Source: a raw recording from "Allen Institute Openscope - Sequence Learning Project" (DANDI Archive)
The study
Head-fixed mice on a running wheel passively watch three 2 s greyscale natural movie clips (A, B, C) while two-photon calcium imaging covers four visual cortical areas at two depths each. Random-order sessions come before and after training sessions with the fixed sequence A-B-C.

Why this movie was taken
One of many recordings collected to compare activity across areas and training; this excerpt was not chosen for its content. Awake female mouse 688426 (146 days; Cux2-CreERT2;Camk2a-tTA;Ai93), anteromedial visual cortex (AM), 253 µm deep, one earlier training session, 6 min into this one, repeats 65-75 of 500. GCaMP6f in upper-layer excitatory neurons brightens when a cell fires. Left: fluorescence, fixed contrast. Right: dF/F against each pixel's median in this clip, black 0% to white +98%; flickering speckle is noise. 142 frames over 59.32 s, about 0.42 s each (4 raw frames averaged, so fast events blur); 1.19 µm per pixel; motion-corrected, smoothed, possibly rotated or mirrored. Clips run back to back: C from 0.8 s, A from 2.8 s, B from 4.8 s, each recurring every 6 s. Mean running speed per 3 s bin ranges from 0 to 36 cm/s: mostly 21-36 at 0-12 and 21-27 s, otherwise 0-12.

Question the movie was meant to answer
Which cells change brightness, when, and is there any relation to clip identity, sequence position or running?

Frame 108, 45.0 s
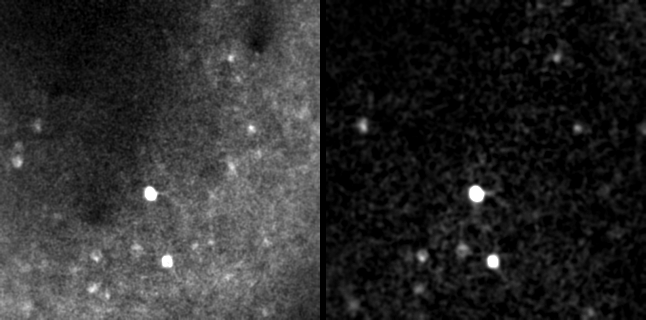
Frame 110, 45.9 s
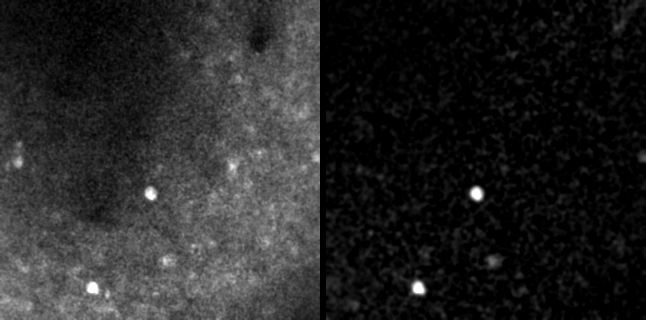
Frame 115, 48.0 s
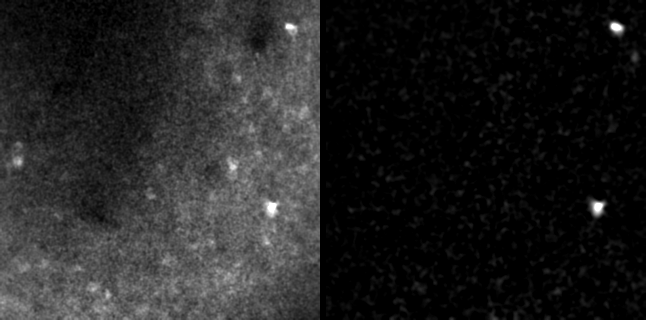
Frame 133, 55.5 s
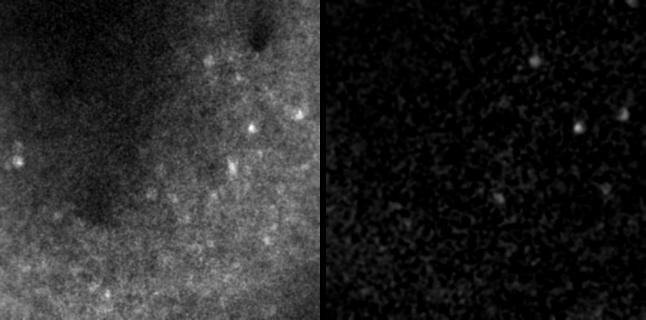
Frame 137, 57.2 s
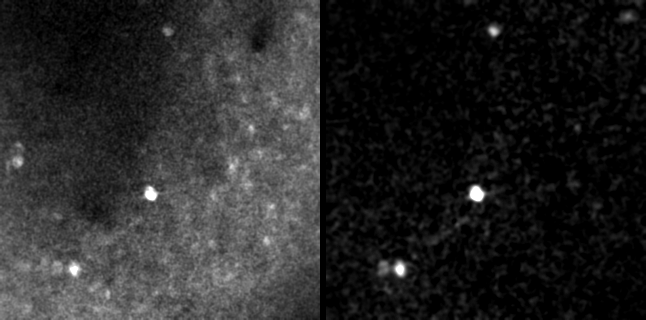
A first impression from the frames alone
Neuropil signal ramps up before clip A starts, ahead of the somatic group. Frames and notes: background climbs in late C before the 45.0 s event. It also climbs from C onset to about 4% at 56.4 s while almost no soma is bright; strong somata follow at 56.4-57.2 s. A rise at 32.8 s also falls at the C-to-A change. Established: neuropil sums axonal and dendritic calcium, so it can rise while local somata stay below spiking threshold. Inference: shared input may build before the sequence restarts, as late-C visual drive, anticipation of A, or a spontaneous ramp. The somata would then be a thresholded, delayed readout. The notes mention the early climb twice but do not join the cases.

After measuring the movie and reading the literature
Background glow slightly leads cells, without anticipating clips
In one minute of mouse visual cortex the diffuse glow between cells tended to brighten a fraction of a second before the cell bodies, but it did not reliably rise before the clip sequence restarted, so there is no evidence that it anticipates the first clip.

The first reader proposed that diffuse fluorescence between cell bodies builds up before the sequence restarts at clip A, with somata following as a delayed readout. These are two claims, and they fare differently.

The decisive test, 500 repeats, cannot be run on this excerpt. In the ten restarts available, neuropil rises through clip C in four and falls in six (mean -0.66%, p=0.85). Its peaks are scattered over the 6 s cycle. The same mouse two days later shows no ramp, and in its random session six C clips average -0.07%. The phase-locking test works, since it finds strong locking in V1 and LM, but a consistent ramp of 1-2% could have been missed here. Anticipation of A is unsupported rather than excluded.

Of the reader's three moments, one holds as described: from 54.7 to 56.4 s neuropil climbs from -2.1 to 3.4% across the field, and somata follow 0.8 s later. At 45.0 s neuropil and somata jump together. At 32.8 s the signal steps at the clip change, and its lag depends on the correction.

The general lead needed more care. Raw somatic ROIs contain out-of-focus neuropil, which pulls the two traces into step. Uncorrected, the median lag over 12 events is 0.12 s; after subtraction at weights 0.7 and 1.0 it is 0.29 and 0.52 s, and all 12 lags are positive. A simulation without any lead gives at most 0.23 and 0.36 s at the 95th percentile. A small lead in this movie is therefore probable, below or near one 0.42 s frame. LM and V1 movies show something similar (0.40, 0.23 s; V1 is at the simulation's limit), while three movies, including both others from this mouse and area, do not (0.03-0.04 s). Averaging four raw frames limits timing, the subtraction weight is assumed, and a one-minute excerpt makes three well-placed events easy to select. Motion does not explain the rises.

The cause of the lead was not tested. Striatal cholinergic neuropil leads somata by up to 2 s, and its authors attribute this to gradual recruitment seen in a population average (PMC6338468); that account fits here, though incoming input would look the same. Movement onset may contribute: neuropil maxima coincide with speed steps in this movie (p=0.001, chosen afterwards), but not in three others. Somatic ramps before repeated stimuli occur without learning elsewhere (PMC13496207, PMC10849505).

What remains is a modest, correction-dependent neuropil lead in 12 of 12 events of one movie and in 2 of 5 others, a visual-cortex case of a known kind, with no demonstrated link to clip A. The record text shown does not report it and no source paper was found.

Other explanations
1. Anticipation of A: about 2%. For: two of the three chosen events rise near A. Against: 4 of 10 restarts up, no phase preference; no ramp in the same mouse two days later. A ramp of 1-2% could be missed.
2. Visual drive by late C: about 4%. For: locking is strong in V1 and LM (0.90, 0.39). Against: not significant in main (p=0.12), and C in the random session gives -0.07% over 6 clips.
3. Shared input with somata as a thresholded, delayed readout, at any clip phase: about 15%. For: 12 of 12 subtracted lags positive, 0.8-1.1 s at 56.4 s. Against: lag 0.03-0.05 s at 45.0 s; lead absent in 3 of 5 other movies; gradual recruitment predicts the same.
4. Movement or arousal onset as contributor (overlaps others): about 30%. For: neuropil maxima in 6 speed-step bins, 3.38 against 1.93%, p=0.001. Against: test chosen afterwards, adjacent bins share an event, 3 s speed bins, 0 of 3 testable other movies (p=0.37-0.46). Sustained running goes with low neuropil in main (r=-0.56), not consistently elsewhere.
5. Motion, focus, mask or subtraction artefact: about 5% for the 56.4 s rise, more for the exact size of the lead.

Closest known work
Nearest: PMC6338468 (opened). Striatal cholinergic neuropil starts rising about 2 s before somatic events and decays faster; the authors consider synaptic input, then conclude it is a population average showing gradual recruitment. Same: neuropil lead. Differs: striatum, GCaMP6s, endoscope, no clip sequence. Left as new: only that a smaller lead (about 0.3 s, correction-dependent) appears in some mouse visual cortex fields.
PMC5519560 (opened, passages): V1 layer 2/3 neuropil is coherent and correlates with mean cell activity (0.41 at 50 µm awake). Same: coupling. Differs: gratings; no lead found in the passages read.
PMC13496207 (opened, passages): somatic ramps before repeated passive stimuli occur in naive mice and are not predictive. Differs: somata, grey gaps.
PMC10849505 (opened, passages): V1 ramping at the end of the grey gap before the next sequence is present at baseline and unchanged by training. Differs: somata, V1.

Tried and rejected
Ramp over ten repeats: none, with limited power for 1-2% ramps. Phase locking: not significant in main; the same test finds it in V1 and LM. My first reading, zero lag, came from somata without neuropil subtraction; subtraction and a no-lead simulation overturned it for main. The simulation with a true 0.4 s lead gives 0.26-0.27 s unsubtracted, above the 0.12 s measured, so the main lead is probably less than 0.4 s on average. Event-triggered neuropil peaks at the somatic event frame in all six movies, with small earlier rises in some. Running onset: main only. Motion and masks: no artefact. A check's motion section crashed and was rerun in a check.

